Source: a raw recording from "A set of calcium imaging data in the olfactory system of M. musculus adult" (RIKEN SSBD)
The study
In vivo two-photon GCaMP imaging of the adult mouse olfactory system (sensory neuron cell bodies, their axon terminals in glomeruli, mitral/tufted cells), comparing activity during nasal airflow (natural, artificial sniffing or continuous) and during odors at several dilutions.

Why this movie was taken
One of a series with benzaldehyde 1:10000 under continuous or periodic airflow; this is continuous airflow (the odor itself may be pulsed). The signal is from mitral/tufted cells, inferred to be dendrites in glomeruli; GCaMP variant not recorded. Both panels show the same 509 x 24 µm strip (0.66 µm per displayed pixel). Top: gray fluorescence, fixed contrast, lightly smoothed. Bottom: blurred dF/F against the 41-46 s mean: black no change, red +30%, yellow +80%, white +150% or more, blue -25%, cyan -50%. 188 frames, 0.106 s apart, each the mean of 3 scans, cover 41.0-60.8 s of a 315 s recording. Stimulus times are not recorded; the first of six presentations is inferred at about 48 s. No motion or bleaching correction; detector offset not subtracted.

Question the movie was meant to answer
Does fluorescence change around the inferred odor time under continuous airflow and, if so, where, when and in which direction?

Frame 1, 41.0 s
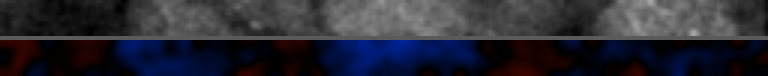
Mitral and tufted cells, the output neurons of the olfactory bulb, fill this strip with what are probably their apical dendritic tufts. Three GCaMP-bright domains, roughly 70 to 90 µm across and separated by dimmer tissue, fit glomeruli. In the mouse, each glomerulus collects axons from sensory neurons expressing one odorant receptor. Their glutamate, helped by external tufted cells, depolarises the tufts, and calcium enters through NMDA receptors and voltage-gated channels. Periglomerular and short-axon cells restrain both terminals and tufts, so an odor can excite some glomeruli and suppress others. GCaMP reports that calcium with a lag of tenths of a second or more.

Steady airflow removes the sniff rhythm that normally packages input, although airflow alone can drive some sensory neurons mechanically. The test is whether dilute benzaldehyde, expected near 48 s, shifts activity against this background.

No odor is expected yet. Calcium in the largest, central domain and in its smaller bright neighbour is modestly below their own 41–46 s average, while the third bright domain stays closer to its mean. Because the dip follows domain outlines, it probably reflects a lull in ongoing activity shared within each glomerulus, though one frame cannot exclude slight movement. The weak rises in dim tissue between them are within what noise would produce.

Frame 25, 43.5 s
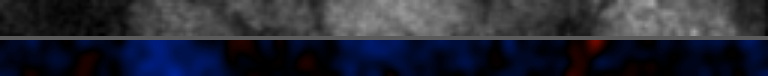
The smaller and central glomeruli burst spontaneously and almost together, before any odor is expected. From lows at 41.0 s, the tufts of the smaller one climb to about 15% above their mean at 41.5 s. The central tufts follow within about 0.1 s and go further, averaging nearly 30% and reaching about 40% in places at 41.6 s. Each rise fills its domain and stops at its border; both are near baseline by 41.9 s and 7–8% below it at 42.1 s.

The third glomerulus keeps its own time. It sits just below its mean during that burst, then rises about 9% at 42.9 s while the central one is low. By 43.5 s the smaller glomerulus is about 9% and the central one about 5% below average.

This supports the earlier reading of a lull between bursts. Rises that respect domain borders and spare the third glomerulus are hard to explain by movement of the whole field. In slices, external tufted cells burst intrinsically even when fast synaptic transmission is blocked (PMC7304284), and gap junctions and glutamate spillover can synchronise tufts within a glomerulus; something similar probably acts here. The near-coincidence of two neighbours hints at a shared trigger, perhaps airflow-driven sensory input, though one event could be chance. Any benzaldehyde response must outlast or exceed these brief transients.

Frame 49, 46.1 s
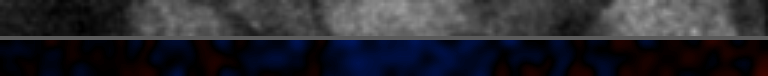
The glomeruli keep firing brief, mostly separate bursts. Tufts of the smaller one rise twice by about 8–10%, at 43.9 and 44.3 s, and then sink to about 10% below their mean by 44.9–45.1 s. The central glomerulus, about 8% low at 45.2 s, jumps to an average of 17% above its mean at 45.6 s, across the whole domain, and is back near it by 45.8 s. Just then the smaller and third glomeruli each rise about 8–9%, and they too fade within 0.2–0.3 s.

Each burst probably begins when excitation recruits many tufts together, then ends as drive fades, periglomerular inhibition builds and calcium is cleared. Neighbours sometimes take turns, which short-axon cells could produce, but they also rise together or in quick succession, so these few bursts show no consistent alternation. A thin process brightening inside the third glomerulus at 44.8 s may be one active dendrite, or slight focal movement.

The system thus approaches the expected odor time near baseline, with no sustained change.

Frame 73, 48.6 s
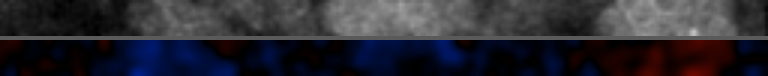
The glomeruli continue their brief fluctuations, and none yet shows a sustained change. The third one flickers: its tufts rise about 5–6% above their mean at 46.7, 47.1 and 47.8 s, but return to or below it in between, including at 48.4 s, and are only about 4% up at 48.6 s. Averaged over these 2.5 seconds they sit 1–2% above baseline, within their earlier fluctuation, so there is no good sign of benzaldehyde-driven input here yet.

The central glomerulus rises about 8% at 46.4 s, drops about 12% below its mean at 47.4 s and climbs to about 12% above it at 48.3 s. Such a quick dip suggests that frequent activity sustains its average calcium, which falls when it pauses, perhaps under periglomerular inhibition. The smaller glomerulus holds a burst of about 8–10% from 47.8 to 48.1 s, just before the central one rises. Both are low together at 48.6 s, again without strict alternation.

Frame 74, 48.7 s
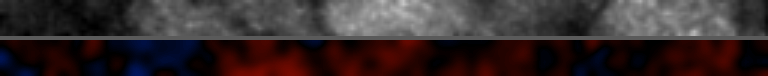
The dimmer tissue between the smaller and central glomeruli rises for the first time, and may be the first to receive benzaldehyde-driven input. Its calcium, almost flat until now and never more than about 4% above its mean, reaches about 8–9% on average and 13% in places within 0.1 s. The smaller glomerulus next to it is still slightly below its mean, so this tissue probably belongs to a separate glomerulus with its own receptor input.

The central tufts recover from about 4% below their mean to 5% above it, well within their usual fluctuation, and the third glomerulus stays about 4% up, unchanged from the previous frame. Only the dim tissue is therefore behaving unusually. The rise is small and lasts one frame so far, so slight tissue movement or an isolated burst could still explain it; persistence must decide.

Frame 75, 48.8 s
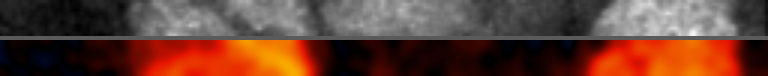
Three glomeruli switch on together, most likely because benzaldehyde has reached their receptor neurons. Within about 0.1 s, mitral and tufted tufts in the smaller glomerulus go from just below their mean to about 30% above it, the dim tissue beside it jumps from 8% to about 55%, and the third glomerulus reaches about 40%. Each rise far exceeds that domain's own earlier bursts and stops at its border, while the central glomerulus stays close to its mean, so whole-field movement is a poor explanation. The dim tissue began one frame earlier, which suggests its drive arrives slightly first or is stronger.

That tissue now stands out behind a dark seam, supporting its being a separate glomerulus. The abruptness suggests that synchronous sensory glutamate release is amplified by external tufted cells and recurrent excitation within each glomerulus. The central one probably receives little benzaldehyde-sensitive input, or is held down by inhibition from its active neighbours. Amplitude alone is not decisive, because the central glomerulus averaged nearly 30% in a spontaneous burst at 41.6 s. The stimulus time is unrecorded, so persistence remains the test.

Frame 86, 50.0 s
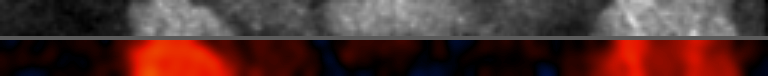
Three glomeruli pass the persistence test: their mitral and tufted tufts roughly double their fluorescence by 49.0 s and stay raised for about a second, so benzaldehyde-driven sensory input is now the best explanation. The drive comes as two waves that all three share. The smaller and dim glomeruli sink to about 42% and 22% at 49.4 s and the third to about 29% at 49.5 s; they then re-peak at 49.6–49.7 s, at about 100%, 66% and 74%. A dip common to separate glomeruli points to a shared cause, such as fluctuating odor or air delivery, the animal's own breathing, or bulb-wide inhibition, rather than independent bursts. In a companion recording of the same field under 0.6 s artificial sniffs, the same three also peak twice, about 0.5–0.6 s apart. The second wave is full-sized only in the smaller glomerulus, so local inhibition or receptor adaptation probably sets its strength.

The central glomerulus does the opposite, sitting about 4–8% below its mean from 49.2 to 49.8 s and recovering as the others fall. This fits inhibition, perhaps by short-axon cells, but its spontaneous dips were as deep.

By 50.0 s the dim glomerulus is nearly at baseline, while the other two keep about 20–35%. In the third, the remaining rise is streaky, with a thin process that may be one active dendrite or a slight focus shift. This could be the response ending or another trough.

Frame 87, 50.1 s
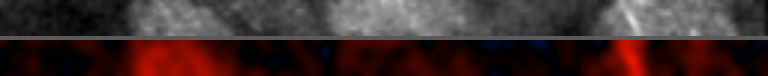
The mitral and tufted tufts are losing calcium fast as the response fades or pauses. In 0.1 s the smaller glomerulus falls from about 35% to 18% above its mean and the third from about 22% to 10%, so both lose roughly half, while the dim one reaches baseline. Receptor input or recurrent excitation has probably weakened, letting pumps and exchangers clear calcium while periglomerular inhibition limits new entry. The tufts fell nearly as steeply between the two response peaks, so this indicator can follow such a decline.

One thin process in the third glomerulus remains about 27% up and now stands out from the fading tufts beside it, which average about 7%. If it is an apical dendrite, its cell may still be firing, or its thicker trunk may clear calcium more slowly than fine branches. A small focus shift could also expose it, although a process at the same place stands out after the response in the companion periodic-airflow recording too, which makes a real dendrite likely.

The central glomerulus is about 5% above its mean, consistent with release from inhibition, but the rise is too small to prove it.

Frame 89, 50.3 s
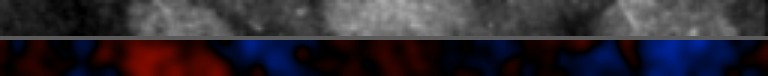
The third glomerulus and the dim one now undershoot, with calcium in their mitral and tufted tufts falling below the pre-odor average. The dim one dips first, by about 3% at 50.2 s, and by 50.3 s they are about 5% and 7% below, while the smaller glomerulus between rest and response still holds about 10%. For the third, this is already slightly lower than any dip it made before odor. Periglomerular inhibition recruited by the response may now outlast the excitation, or tired sensory terminals may release less glutamate, removing even ongoing drive. Spontaneous dips in the central glomerulus were deeper, however, so a pause between bursts remains possible.

The thin process falls from about 27% above its mean to about 3%, at least as fast as the surrounding tufts. That weakens my suggestion that its cell was still firing; a trunk that started its decline later, or a focus shift, fits better.

The central glomerulus rises about 9% at 50.2 s, then returns near its mean, another brief fluctuation rather than sustained release from inhibition.

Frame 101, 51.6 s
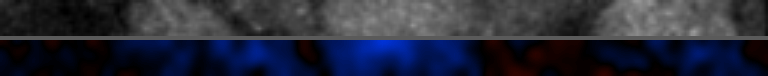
The glomeruli that responded to benzaldehyde now settle into a lasting low-calcium state. Mitral and tufted tufts in the third glomerulus and the dim one average about 7% below their means from 50.4 to 51.6 s, although the third eases slightly toward the end. This outlasts the earlier spontaneous dips, which weakens my suggestion of a mere pause between bursts. Bleaching is unlikely, because it should not begin so abruptly and the dim tissue between the central and third glomeruli stays at its baseline. Prolonged periglomerular inhibition, reduced sensory release or after-hyperpolarisation of the mitral and tufted cells could each explain it.

The smaller glomerulus lets go last and unevenly. Most of its tuft fades by 51.0 s, but one patch beside a thin bright process rises to about 25% at 50.5–50.7 s and stays raised, with fluctuations, until 51.4 s. A few dendrites there may still be active, although a focus shift remains possible. By 51.6 s this domain is also slightly low.

The central glomerulus still fluctuates, returning near its mean at 51.2 s, then falling about 10% below it by 51.6 s, about as deep as its pre-odor troughs.

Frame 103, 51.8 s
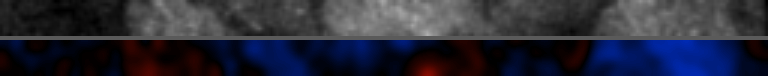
The third glomerulus loses more calcium while the smaller one begins to recover. Mitral and tufted tufts in the third go from patchily low, about 4% below their mean at 51.6 s, to about 12% below it across most of the domain by 51.8 s. The easing I noted there was therefore not the start of steady recovery. Fresh periglomerular inhibition or a further drop in ongoing sensory drive may be added, although this glomerulus always fluctuates by a few percent around its level.

The smaller glomerulus goes from about 4% below its mean to 3% above it, too little to call a burst. The dim one stays about 7% low. After-effects thus seem to be set largely within each glomerulus rather than across the whole bulb.

The central tufts recover from their trough to near their mean within 0.2 s, fitting their usual fluctuation. One spot at the strip's edge reaches about 15%, perhaps a few active dendrites or tissue shifting into view.

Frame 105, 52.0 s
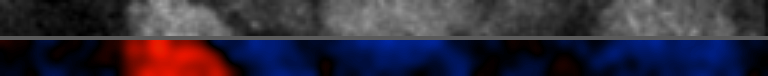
The smaller glomerulus fires a full burst on its own while its neighbours stay low, so its tufts are readily excitable again. Its mitral and tufted tufts climb from about 3% above their mean at 51.8 s to 11% at 51.9 s and 25% at 52.0 s, filling the domain up to its border. That clearly exceeds its largest pre-odor burst, about 15%. The dim glomerulus, its partner in the benzaldehyde response, stays about 9% low, so this is probably local rather than renewed odor drive. In slices, external tufted cells can rebound from GABA-mediated inhibition, helped by the hyperpolarisation-activated current (PMC7304284); release from periglomerular or short-axon inhibition may trigger something similar here, with recurrent excitation recruiting the other tufts. Only a shallow low preceded it, however, so spontaneous bursting is as likely.

The third glomerulus eases from about 13% to 9% below its mean, too briefly to call recovery. The central one slips about 7% low. Its edge spot vanishes within 0.1 s, fast for GCaMP, which favours tissue shift over active dendrites.

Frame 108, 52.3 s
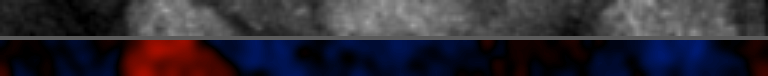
The burst in the smaller glomerulus peaks and falls without recruiting its neighbours. Its mitral and tufted tufts reach about 30% above their mean at 52.1 s, roughly twice its largest pre-odor burst, then drop together to about 14% by 52.3 s. Calcium entry has probably nearly stopped, as shared excitation ends and periglomerular inhibition catches up, leaving pumps and exchangers to clear the rest.

A halving in 0.2 s shows again that this indicator can follow rapid falls. The second-long benzaldehyde response therefore needed continuing calcium entry rather than slow GCaMP decay.

The adjoining dim glomerulus stays about 6% low, so excitation stays within the bursting glomerulus. The third also remains about 6% low across much of its tuft, now two seconds after its undershoot began, while the central glomerulus drifts from about 8% to 4% low, within its usual fluctuation.

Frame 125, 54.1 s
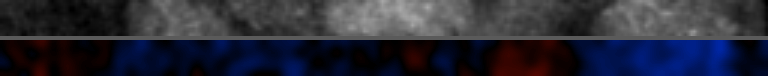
The central glomerulus takes its turn to burst, averaging about 14% above its mean across the domain at 53.8–53.9 s after lying about 8% low at 53.5 s, and it is back near its mean by 54.1 s. External tufted rebound from hyperpolarisation could produce such a sequence, as at 45.2–45.6 s. Lows this deep are common in this glomerulus, however, and the one at 51.6 s ended without a burst, so the evidence for rebound is weak. The neighbours do not join in, so renewed odor drive is unlikely.

The smaller glomerulus rises again to about 19% at 52.5 s before its burst ends, as if recurrent excitation fired a second time. It then sinks about 6–7% low by 53.0 s and reaches 10% low at 53.9 s, so its recovered excitability is intermittent. The central tufts also rise briefly by about 8% at 52.8 s. The third glomerulus returns near its mean at 53.5 s, then falls to about 11% low by 54.1 s. Only the dim glomerulus has stayed low throughout, nearly four seconds, consistent with lasting inhibition or reduced sensory release.

Dim tissue between the central and third glomeruli rises about 4–5% in a rounded patch, slightly above its usual fluctuation and not in step with the central burst; it may be another weakly labelled glomerulus.

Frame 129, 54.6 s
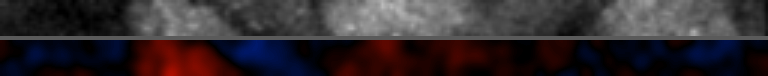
The smaller and central glomeruli come out of their lows almost together, which argues against strict turn-taking. Tufts in the smaller one start first, patchily at 54.4 s, then recruit the whole domain to about 12% above their mean by 54.6 s. This gradual build-up fits recurrent excitation drawing in more mitral and tufted dendrites. The central tufts are still about 7–8% low at 54.3–54.4 s, then move to about 5% above within 0.1 s, a modest rise within their usual fluctuation. Shared airflow-driven input could have helped align the two, but so could chance.

The third glomerulus eases from about 11% low to near its mean, without a burst. It also did so briefly at 53.5 s, so its depression may be lifting intermittently. The dim glomerulus remains about 5% low right up to its bursting neighbour's border, now for over four seconds, so its suppression is still local.

The rounded patch between the central and third glomeruli returns close to baseline. Its changes are near its noise level and do not follow the central tufts, so whether it is a separate, weakly labelled glomerulus stays open.

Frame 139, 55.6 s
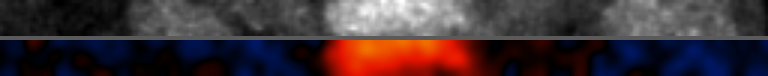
The central glomerulus fires its largest burst so far, and it does so alone. Its mitral and tufted tufts, about 7% below their mean at 55.3–55.4 s, leap to an average of about 33% above it by 55.6 s, with nearly 50% in the core, and the rise ends at the domain's border. That is slightly more than its burst at 41.6 s. Intrinsic external tufted bursting, spread by recurrent excitation, could produce it; an abrupt sensory volley could do the same. The low before it is no deeper than this glomerulus often shows between bursts, so it says little about rebound.

The burst approaches the size of the first benzaldehyde rises at 48.8 s, so amplitude alone is a weak mark of odor. Shared onset and second-long persistence remain the better evidence. With its neighbours silent, delayed odor drive is unlikely.

The smaller glomerulus ends its burst by 54.9 s and rises about 6% at 55.1 s, close to a similar small central rise, which hints at shared input. The third stays about 3–5% low, and the dim one about 4% low, so both are nearer their means than just after the response.

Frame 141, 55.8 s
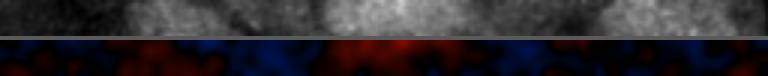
The central glomerulus ends its burst as abruptly as it began. Its mitral and tufted tufts fall from about 33% above their mean to 20% at 55.7 s and 5% by 55.8 s, with the side facing the third glomerulus already near baseline. So brief a peak suggests that calcium entry largely stopped almost at once, probably because periglomerular inhibition or spike after-hyperpolarisation cut off recurrent excitation. Despite its odor-like size, this event lasted only a few tenths of a second, which strengthens persistence as the better mark of the benzaldehyde response.

As the central tufts fall, the smaller glomerulus goes from near its mean to about 4% above it, within its ordinary fluctuation, so this is no evidence for release from lateral inhibition. The dim glomerulus stays about 5% low. The third is patchy but close to its mean by 55.8 s.

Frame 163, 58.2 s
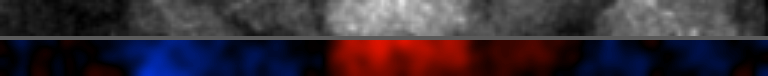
The smaller and central glomeruli burst in quick succession, and then the central one bursts alone. The smaller glomerulus peaks first, at about 15% above its mean across the domain at 56.8 s, and is back at baseline by 57.0 s. The central tufts, about 9% low at 56.5–56.6 s, rise to about 9% above their mean at 57.0 s, roughly 0.2 s behind. This repeats the order seen at 41.5–41.6 s and could mean shared airflow-driven input or excitation passing between neighbours, though two such pairs could be chance.

The central glomerulus then falls back and reaches about 18% across the domain at 58.2 s. With rises at 53.8, 54.6, 55.6 and 57.0 s, its bursts come irregularly, about 0.7–1.4 s apart, fitting intrinsic external tufted bursting or fluctuating airflow-driven input. The smaller glomerulus is already about 10% low at 57.8–58.0 s and about 12% low at 58.2 s. Its decline precedes the second central burst, so that burst cannot be its sole cause.

The dim glomerulus stays about 4% low, while the third briefly touches its mean near 57.7 s. The patch beside the central glomerulus rises about 6% with the 58.2 s burst. It did not move with the stronger burst at 55.6 s, which argues against simple scattered light.

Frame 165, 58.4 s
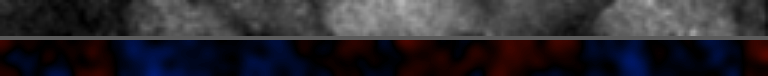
The central glomerulus ends its burst within about 0.2 s, the same quick shut-off it showed after 55.6 s. Its mitral and tufted tufts fall from about 18% above their mean to 14% at 58.3 s and 2% by 58.4 s, across the whole domain. Calcium entry has probably nearly stopped together in many dendrites, through periglomerular inhibition or after-hyperpolarisation, leaving pumps and exchangers to clear the rest.

The patch between the central and third glomeruli declines more slowly, from about 6% to 4% as the central signal collapses. Scattered light should have faded in step, so this favours a separate, weakly labelled glomerulus, perhaps with some shared drive, although the change is only about twice its noise.

The smaller glomerulus eases from about 12% to 5% below its mean as its neighbour quiets. That could be release from lateral inhibition, but its decline began before the burst, so its own cycle is as likely. The dim and third glomeruli stay slightly and patchily low.

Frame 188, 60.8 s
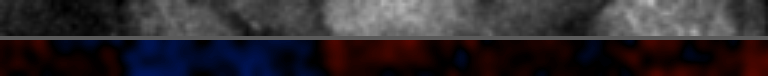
The central glomerulus keeps firing small bursts at roughly one-second intervals. Its mitral and tufted tufts sink about 10% below their mean at 58.6 s, rise to about 10% above it at 59.3 s across the domain, rise again by about 5% at 60.2 s and by about 4% at 60.8 s, with lows of about 5–6% between. The spacing varies and the size shrinks, so an irregular mix of intrinsic bursting, inhibition and airflow-driven input fits better than a fixed pacemaker.

The smaller glomerulus stays mostly about 3–9% low, briefly reaching its mean at 59.9 s and dipping deepest, about 13%, at 60.5 s. The two after-odor lows are meanwhile easing. The dim glomerulus, about 7% low in the first seconds after the response, is now about 3% low, and the third has come from about 7–8% low to around its mean after 59.7 s, ending about 3% above. Bleaching would push both the other way, so their undershoot looks like a slowly lifting inhibition or a slowly recovering sensory release.

No second shared, sustained rise appears: the one near 48.8 s remains the only odor-like response.

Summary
Mitral and tufted cells probably send the dendritic tufts seen here into glomeruli, where sensory axons excite them, external tufted cells amplify that drive, and local interneurons restrain it. GCaMP reports the resulting calcium. Before the response, the smaller and central bright glomeruli burst briefly, averaging 8–28% above their means, once almost together and otherwise with no fixed order; the third varied little and the dim neighbour of the smaller one was nearly flat. The dim one rose first, slightly, at 48.7 s. By 48.8 s it, the smaller one and the third were climbing steeply, roughly doubling by 49.0 s. All three dipped together at 49.4–49.5 s, re-peaked at 49.6–49.7 s and largely faded by 50.3 s. The central one was not recruited and sat 4–8% low meanwhile. The third and dim glomeruli then fell about 7% below baseline and eased back over the next ten seconds. The smaller glomerulus burst alone to about 30% at 52.1 s, and the central one kept bursting irregularly, averaging 33% at 55.6 s. Interneuron inhibition may shape these lows, but the movie does not show it directly.

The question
Yes for a change, with the odor as its likely cause. Three domains rise together at 48.7–48.8 s, peak at about +85 to +110% near 49.0 s, peak again about 0.6–0.7 s later and are largely over by 50.3 s. The dim and third then go about 7% below baseline, as at 51.6 s. The central glomerulus shows no sustained rise, and its dip is no deeper than its spontaneous ones. Shared onset, size and persistence make benzaldehyde the best explanation. A companion recording of the same field under periodic airflow shows the same three domains responding, within about 0.2 s of the same inferred time, and the same central glomerulus left out. There, before odor, all four followed the 0.6 s sniff rhythm; here that rhythm is absent. The movie cannot prove the cause, because it covers one presentation with no recorded stimulus time, no odor-free trial, and no motion or bleaching correction. Unsubtracted detector offset also makes percentages hard to compare between domains.

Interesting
1. The dim and third glomeruli stay low for seconds after responding, then drift back up, while background and weakly labelled tissue stay flat. This could reflect lasting periglomerular inhibition, sensory adaptation or after-hyperpolarisation. I am fairly sure of the undershoot, which also appears under periodic airflow, but not of its cause. Averaging all six presentations, imaging sensory terminals and blocking GABA receptors locally would help separate these.

2. The response has two waves shared by three glomeruli, although airflow is labelled continuous. This could mean fluctuating odor delivery, the animal's own breathing, or bulb-wide feedback inhibition. I am sure of the shared dip, less of its cause. Recording odor concentration and respiration during imaging would test it.

3. The smaller and dim glomeruli respond to odor together, yet the smaller bursts alone at 52.1, 54.6 and 56.8 s. Shared odor input could therefore coexist with locally confined excitation. I am fairly sure of the dissociation, less that they are separate glomeruli. Receptor-specific axon labelling and repeated odor trials could test this.

